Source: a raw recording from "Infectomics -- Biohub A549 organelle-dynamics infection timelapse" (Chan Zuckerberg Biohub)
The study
Live A549 human lung adenocarcinoma cells carrying fluorescent reporters were imaged over time on Mantis, a combined label-free and light-sheet microscope. This experiment has 30 fields with Zika virus (MOI 5, five wells) and 6 uninfected fields (one well, D6).

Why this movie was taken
It is one Zika field from a collection recording organelle dynamics during infection; nobody chose it for what it shows. Left panel: green is G3BP1, a cytosolic protein that gathers in stress granules; magenta is pAL17, a viral infection reporter. From general knowledge, not the record, sensors of this kind are anchored in the endoplasmic reticulum and move into the nucleus once the viral protease cuts them. Right panel: label-free phase of the same field, one plane. There are 55 frames, 30 min apart, from 3 to 30 h after infection, taking the archive's 'hours post perturbation' as the first frame; 0.227 µm per pixel. Fluorescence is a projection that may miss part of the cells' depth, shown at gamma 0.7 with fixed contrast; bright parts can saturate. Bleaching, drift and focus are uncorrected. Fields of one well may overlap.

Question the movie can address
What do the G3BP1 distribution, the reporter signal and cell shape do over time in cells given Zika virus, and do cells differ?

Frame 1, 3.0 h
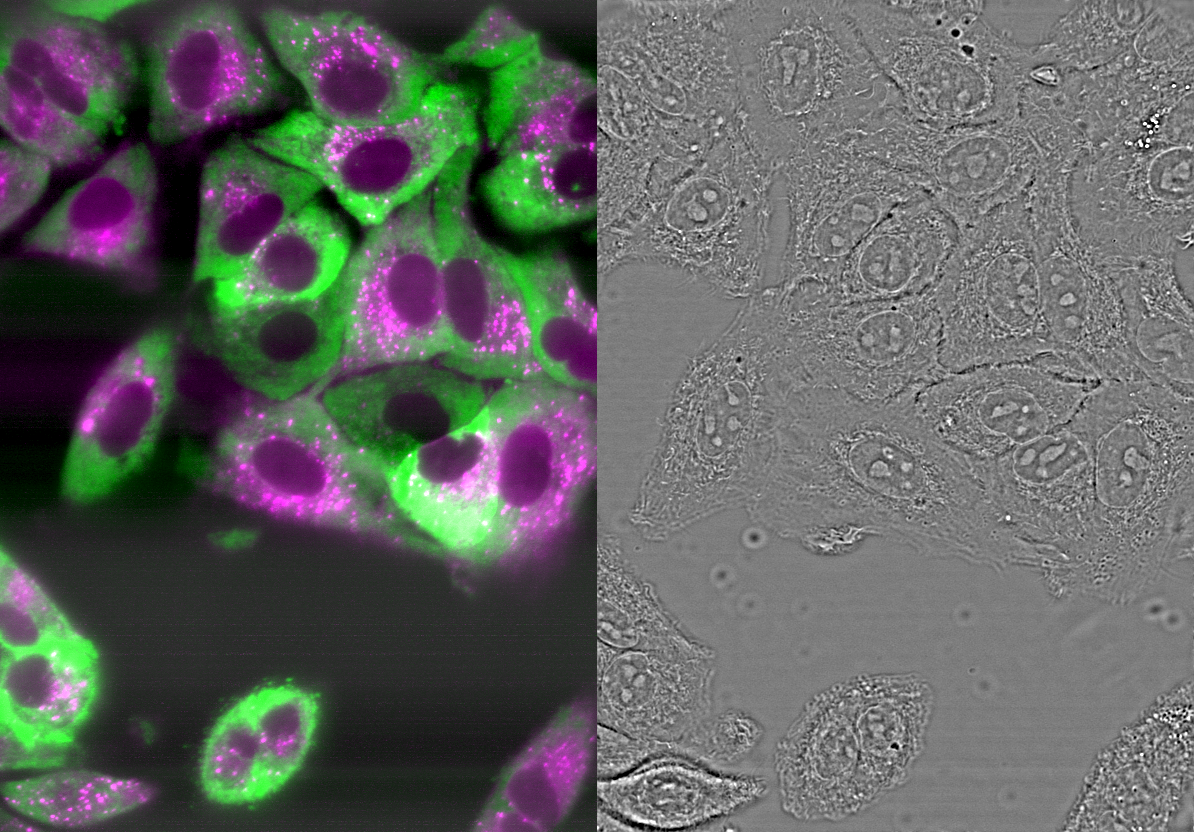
These are A549 lung epithelial cells exposed to Zika virus, a positive-strand RNA virus whose genome is translated at the endoplasmic reticulum into a polyprotein cut partly by the viral NS2B-NS3 protease. If pAL17 works like other sensors of its kind, that protease frees it from the ER to enter the nucleus. G3BP1 is an RNA-binding protein that normally stays dispersed in the cytosol; when translation initiation stalls, it condenses with untranslated mRNA into stress granules, and in other studies Zika often blunts this response. The movie can therefore compare protease activity, stress signalling and cell health cell by cell.

At 3 h the cells look unstressed. G3BP1 fills the cytoplasm smoothly and is excluded from nuclei, with no clear granules, though its level varies widely between neighbours. The reporter sits mostly in perinuclear puncta, probably ER-derived or endolysosomal accumulations, with a moderate nuclear haze in many cells and almost none in a few. So early, that haze is more likely baseline than cleavage, so later nuclear gain must be judged against each cell's own start. Cells are spread in a cohesive island with intact nuclei and distinct nucleoli. One isolated body holds two nuclei within a ragged, G3BP1-rich margin; a tightly pressed pair of cells is likelier than one binucleate cell.

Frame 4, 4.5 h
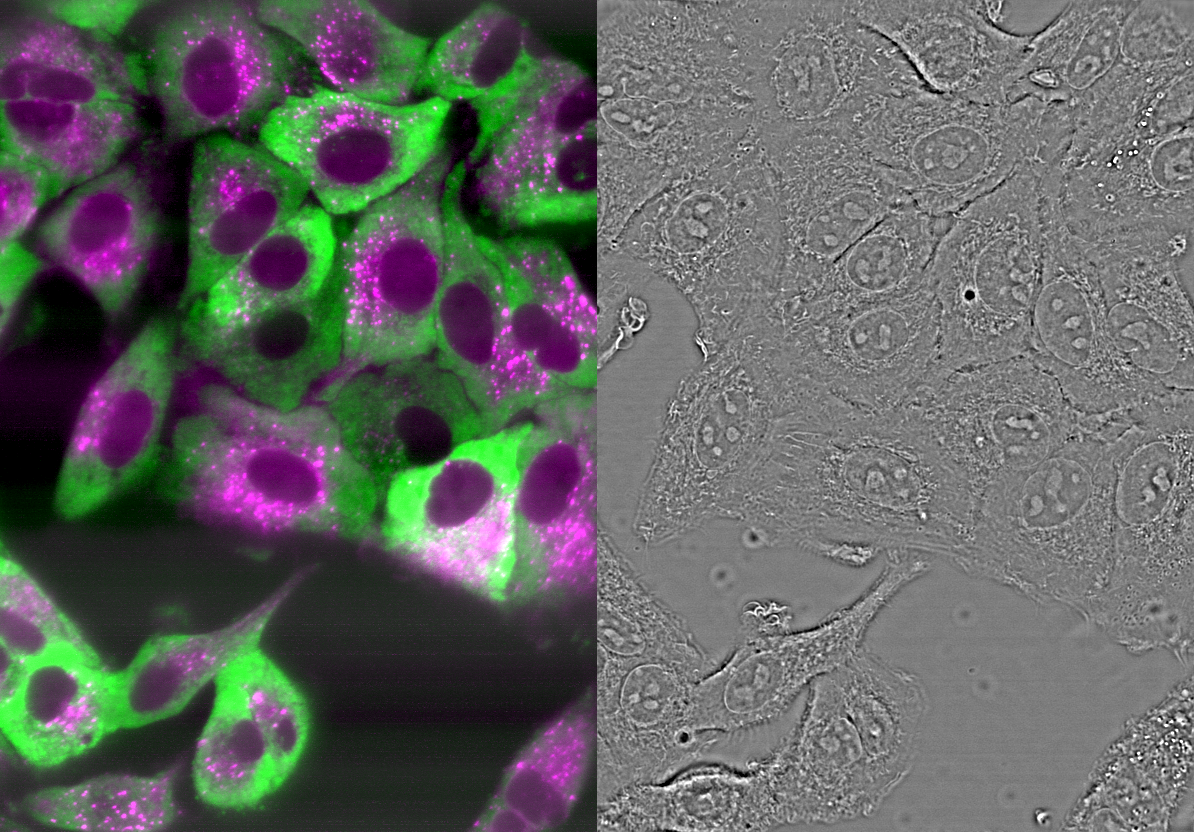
The cells are still behaving as motile, unstressed epithelial cells, with no sign yet that viral protease has altered the reporter. G3BP1 stays diffuse in the cytoplasm without convincing granules, so translation has probably not stalled enough to assemble them. pAL17 remains in perinuclear puncta over a similar nuclear haze, and the nearly dark nuclei stay dark, which supports reading that haze as each cell's baseline. Zika may have entered and begun translating, but this reporter does not show it.

What changes is movement. A cell emerges from the small lower cluster and elongates behind a ruffling front; by 4.5 h its tapered process reaches the island's margin, probably through actin-driven protrusion and adhesion. The isolated two-nucleus body proves to be a tight pair of cells: by 4 h a thin G3BP1-poor seam runs between the nuclei. The pair loses its ragged fringe, spreads a smoother edge and meets the migrant. In the strongly G3BP1-expressing cell at the island border, the indented nucleus rounds out as the cell shifts toward free space, probably because crowding by its neighbour eases.

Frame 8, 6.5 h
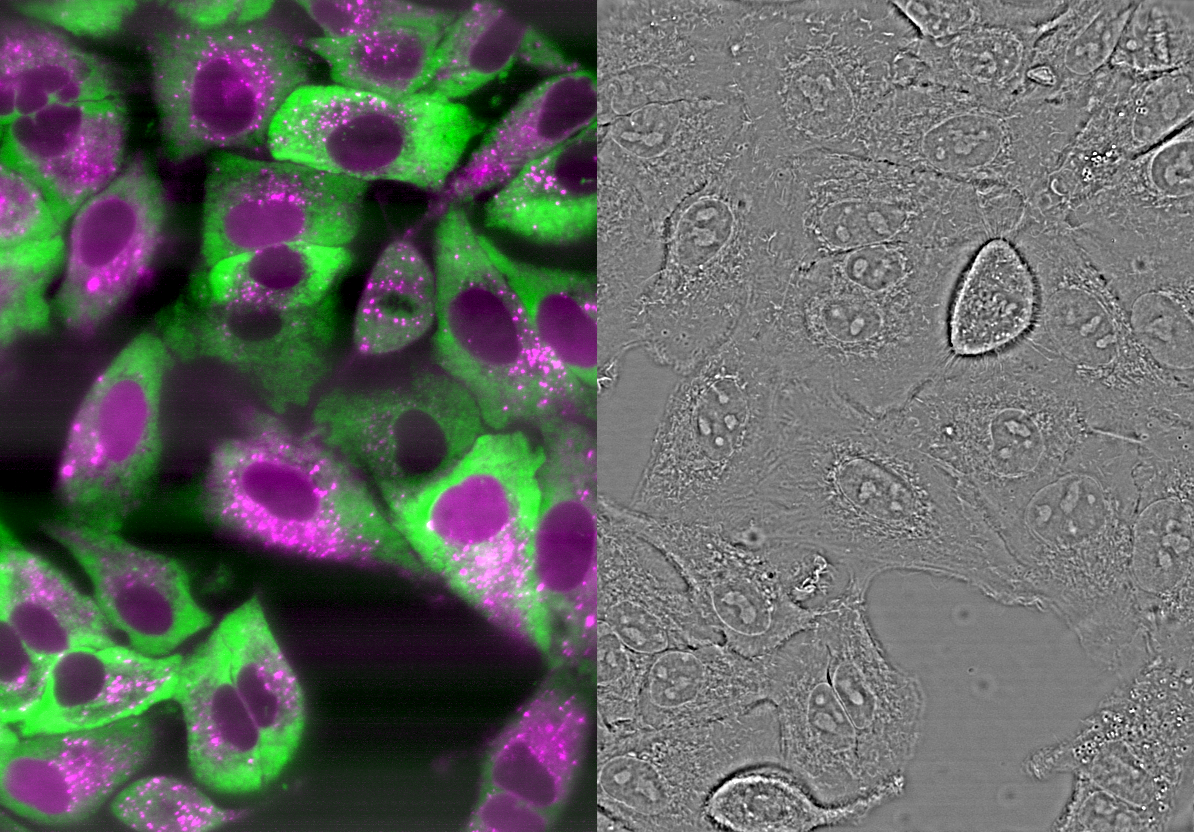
Viral protease may now be acting in a few cells. pAL17 rises inside the nucleus of the strongly G3BP1-expressing border cell, the upper cell of the tight central trio and, more modestly, the spindle-shaped cell at the island's edge. The gain builds over successive frames while the trio's lowest nucleus stays dark, so bleaching or a field-wide brightness change cannot explain it. Cleavage releasing the reporter is the likely cause, though altered expression or nuclear import remains possible. G3BP1 still forms no clear granules, so these cells show no visible stress-granule response.

Others keep cycling. A cell at the island's top rounds at 5 h, appears as two daughters by 5.5 h, then flattens. A central cell rounds between 6 and 6.5 h, keeping retraction fibres; its nuclear outline disappears and a dark central band probably marks aligned chromosomes. The migrant's process shortens after 5 h as it respreads beside the lower cluster.

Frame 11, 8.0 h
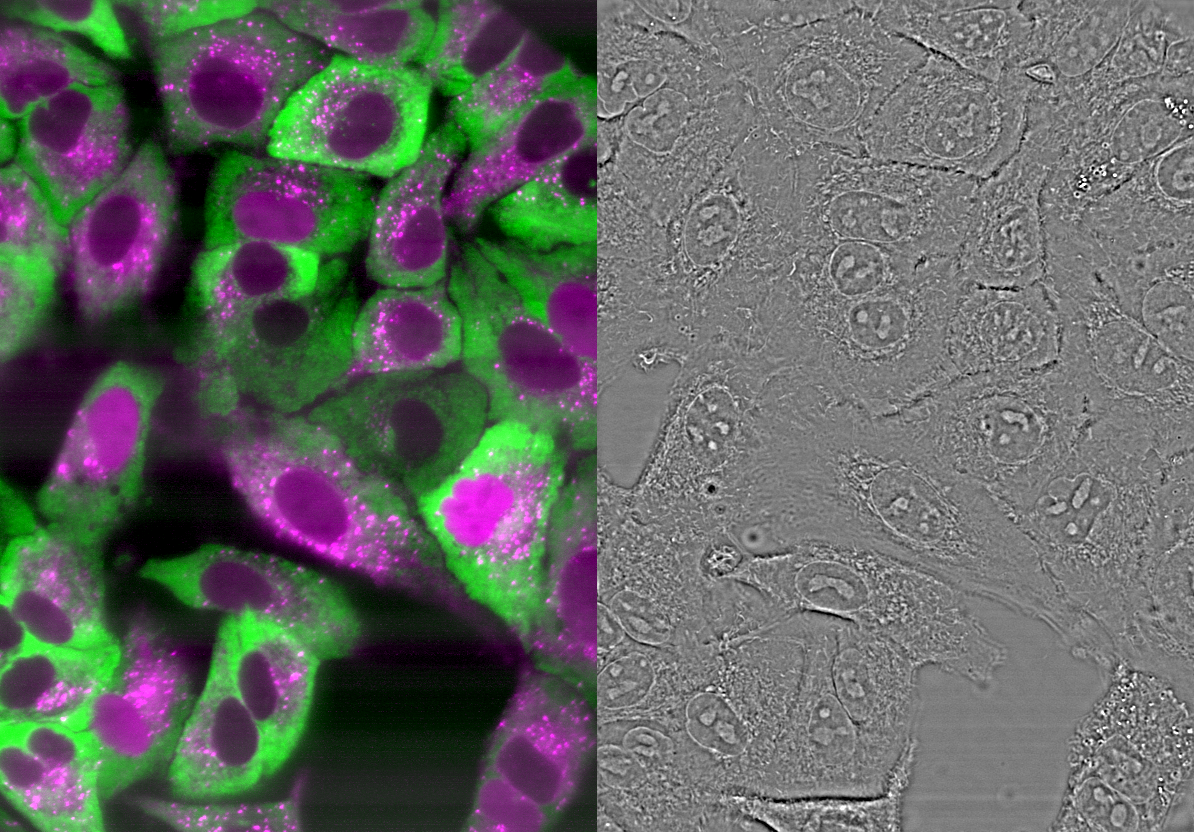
Reporter release is accelerating in a minority of cells, which strengthens the case for viral protease activity. In the strongly G3BP1-expressing border cell, nuclear pAL17 climbs at each time point until it outshines the cytoplasm, and its nucleus becomes lobed again. The spindle-shaped cell gains more slowly, as does a lower-cluster cell that has moved up beside the tight pair. The trio's lower nuclei and both nuclei of the pair remain dim, so onset differs between neighbours, perhaps through differences in viral entry or replication. G3BP1 stays diffuse even in the brightest responder: reporter activation here precedes any visible stress granules.

The central mitotic cell has divided by 7 h, and its daughters flatten by 8 h with nucleoli re-forming. Their nuclear pAL17 is weaker evidence of cleavage, because nuclear envelope breakdown lets compartments mix. The migrant now extends a broad lamella over the open substrate while its rear narrows to a tail. The paired cells slide along their shared border, visible as a seam in both G3BP1 and phase, so their nuclei shift past each other as the pair elongates.

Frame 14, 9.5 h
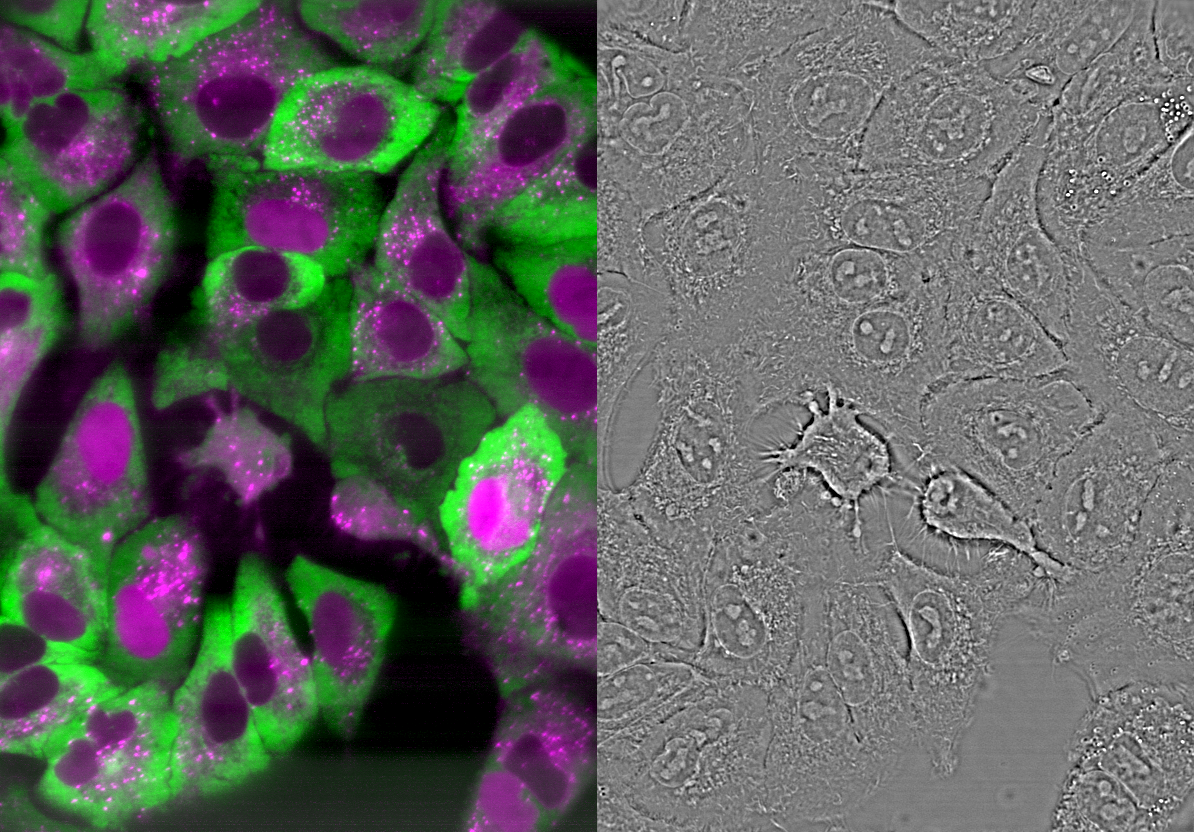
Mitosis and protease activity now proceed side by side. The large, puncta-rich cell at the island's lower edge enters mitosis while still spread: by 9 h its nuclear boundary and nucleoli are gone and pAL17 puncta crowd the former nuclear area, as expected when the envelope breaks down. By 9.5 h two contracted bodies occupy its place, tethered by retraction fibres. They are most likely daughters just after cytokinesis, although rounding and chromosome separation fell between time points and the more ragged body shows no clear nucleus. Contraction and fragmentation of a dying cell therefore remain a less likely alternative.

Reporter release continues in the border cell, whose nucleus becomes smoother and far brighter than its surroundings while its cell body narrows. The responder beside the tight pair of cells also gains nuclear pAL17, whereas the spindle-shaped cell stays near its earlier level. The border cell's G3BP1 looks patchier, but thickness and overlapping pAL17 could explain this, so stress granules remain unproven. The migrant withdraws its broad lamella and becomes compact.

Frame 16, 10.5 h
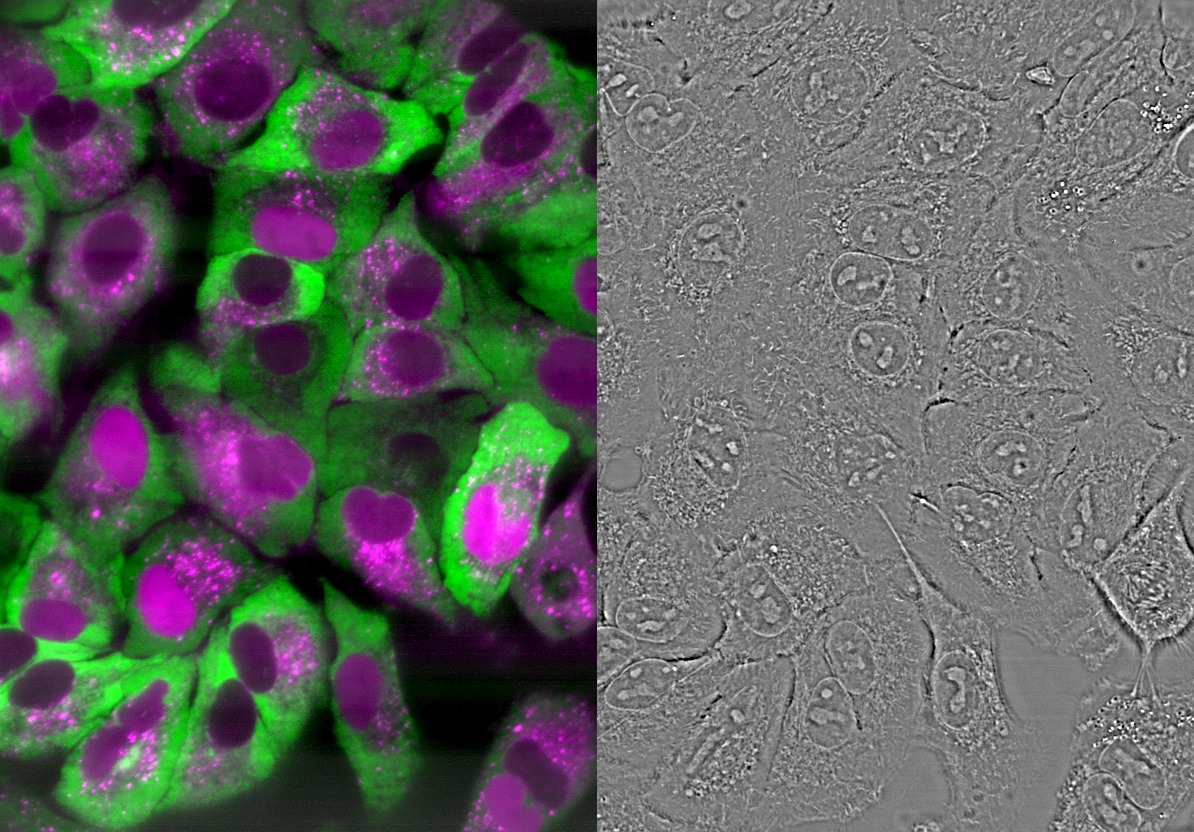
The two contracted bodies were daughters of a completed division: by 10 h both have respread into flat cells, each with a smooth nucleus and pAL17 puncta gathered beside it. This settles the earlier doubt about cell death. Rebuilt adhesions and actin-driven spreading probably closed the gap within 30 min, and by 10.5 h both nuclei are indented and nucleoli are visible. Their nuclear pAL17 may partly reflect mixing during mitosis, so it is weak evidence of protease activity.

Another cell, beside the border cell, probably enters mitosis by 10.5 h. It contracts onto retraction fibres and loses its clear nuclear outline, though early death is not yet excluded.

The responder near the lower cluster keeps gaining nuclear pAL17, while the border cell stays brightest. The trio's two lower nuclei are both dim but no longer alike: the middle one holds its baseline, while the lowest, nearly black until 8 h, has crept above its own cytoplasm, a possible slow, weak release. G3BP1 shows no convincing granules, so division and reporter release continue without a visible stress-granule response. The migrant elongates toward open substrate, trailing a thin tail still attached behind it.

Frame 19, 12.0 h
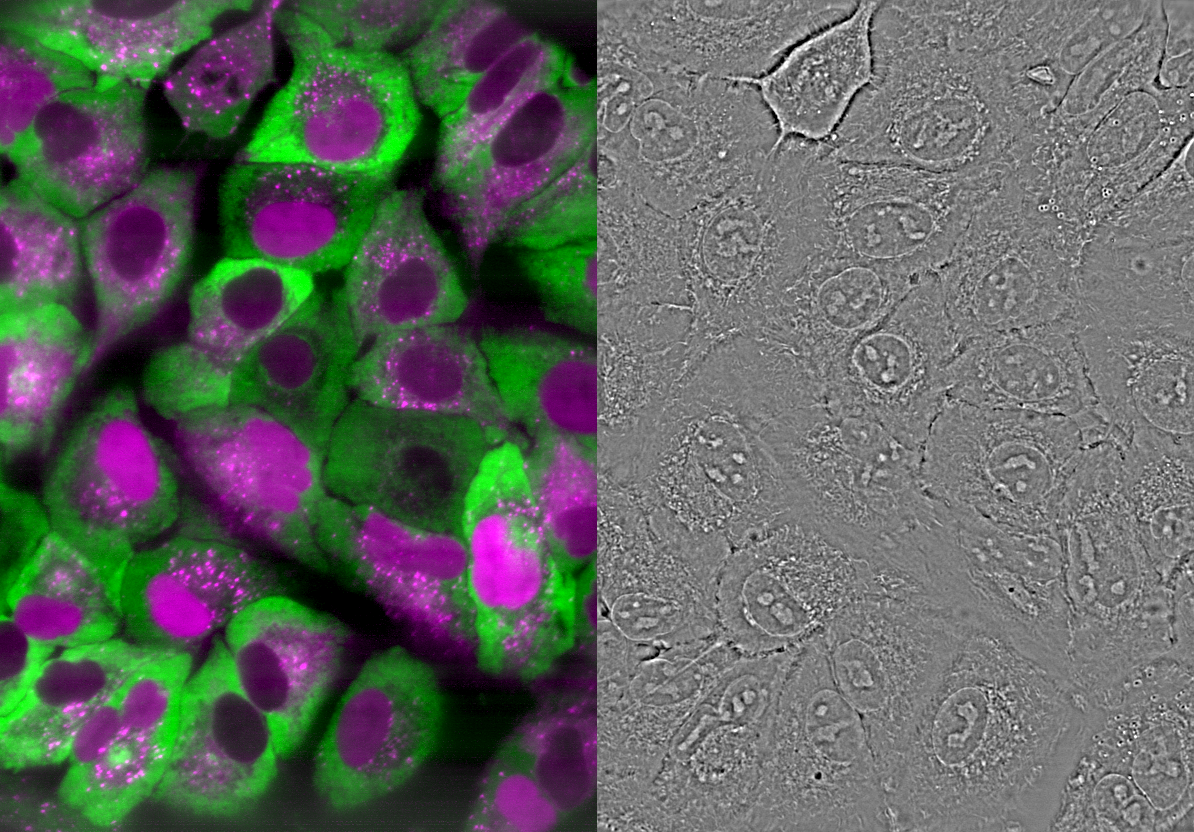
Protease activity probably continues to rise unevenly: the border cell's nucleus remains brightest for pAL17, the spindle-shaped cell gains again after its pause, and the trio's middle nucleus stays at baseline. The trio's lowest nucleus is still faint, but its pAL17 now clearly exceeds that of its cytoplasm, reversing the early ratio, so this cell is probably a slow responder with little reporter. In several cells the nucleus bends more deeply. A lower-cluster nucleus folds around a patch of puncta in which G3BP1 is starting to gather, and the border cell's nucleus is notched beside a mottled G3BP1 zone. In other studies Zika builds perinuclear membrane compartments that indent nuclei, but a centrosome, Golgi or crowding could do the same. G3BP1 still forms no convincing scattered granules; white specks in the border cell probably include overlapping pAL17.

The suspected mitosis beside the border cell is confirmed: two daughters with re-formed nuclei appear by 11 h and then flatten. At the island's top, another cell contracts abruptly between 11.5 and 12 h onto retraction fibres and loses its nuclear outline, probably entering mitosis. The migrant loses its tail by 11 h, then spreads into a broad, less polarised shape, having apparently released its rear adhesion.

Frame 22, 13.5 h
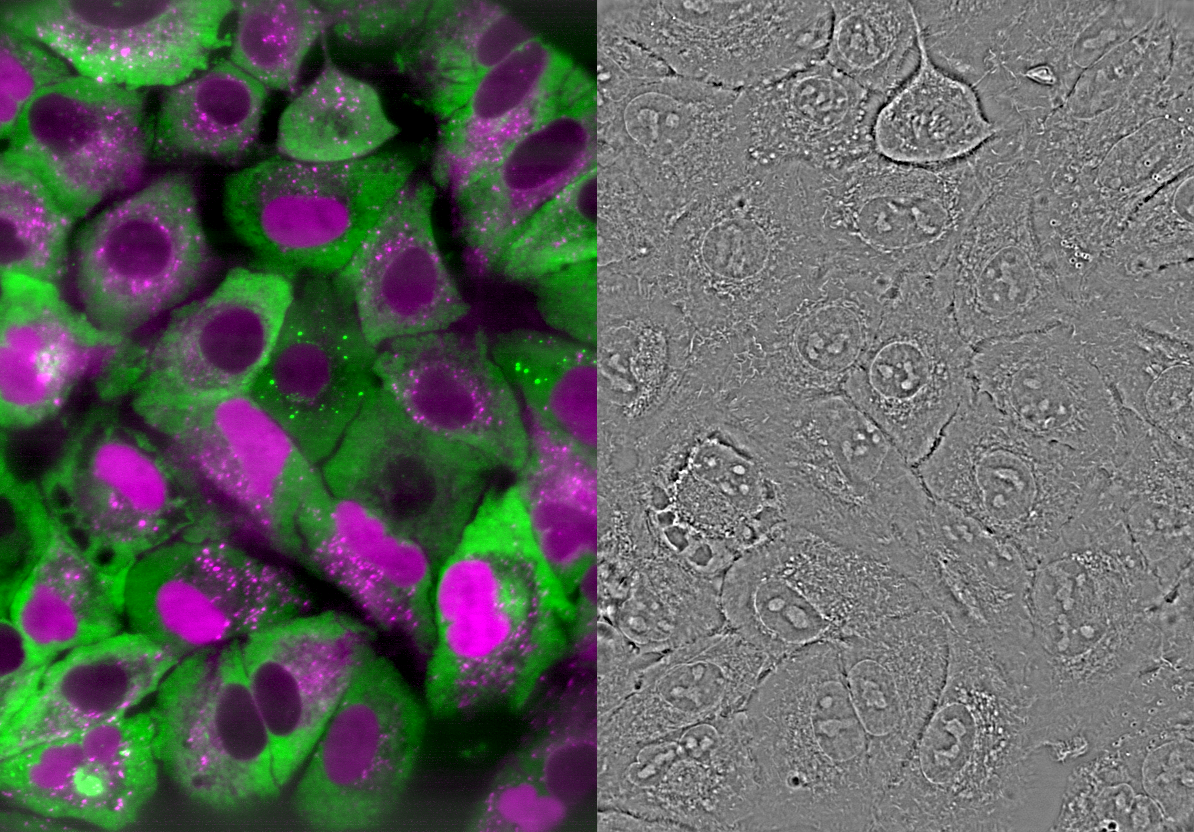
Stress granules now appear, in cells with modest reporter release. In the trio's lowest cell, G3BP1 shifts from diffuse to many small cytoplasmic foci between 12.5 and 13 h, and they persist. Its nuclear pAL17 is faint beside the brightest responders, but it is roughly three times its level at 8 h and three times its own cytoplasm, while the dark nucleus of the cell below has not changed. Weak protease activity therefore probably preceded the granules. Stalled translation probably drives the condensation, whether from early sensing of viral RNA or another stress. A second cell, at the field's edge, has foci by 13.5 h beside a moderately pAL17-positive nucleus; the brightest responders have none. Viral suppression of granules there would fit, since Zika blocks arsenite-induced granules in Huh7 cells (PMC6613768), but is unproven.

In the folded lower-cluster nucleus, the gathering G3BP1 has condensed into one compact mass within the notch, unlike scattered granules. G3BP1 joins Zika replication sites in other work (PMC6613768), so a perinuclear viral compartment is plausible, though an aggregate is possible.

One strong responder abruptly develops large G3BP1-free peripheral spaces, either vacuoles or retraction gaps; Zika causes vacuolation in other studies. At the island's top, the mitosis yields two daughters that reflatten, and their G3BP1-rich neighbour then contracts, its nuclear pAL17 dispersing as if the envelope had broken down.

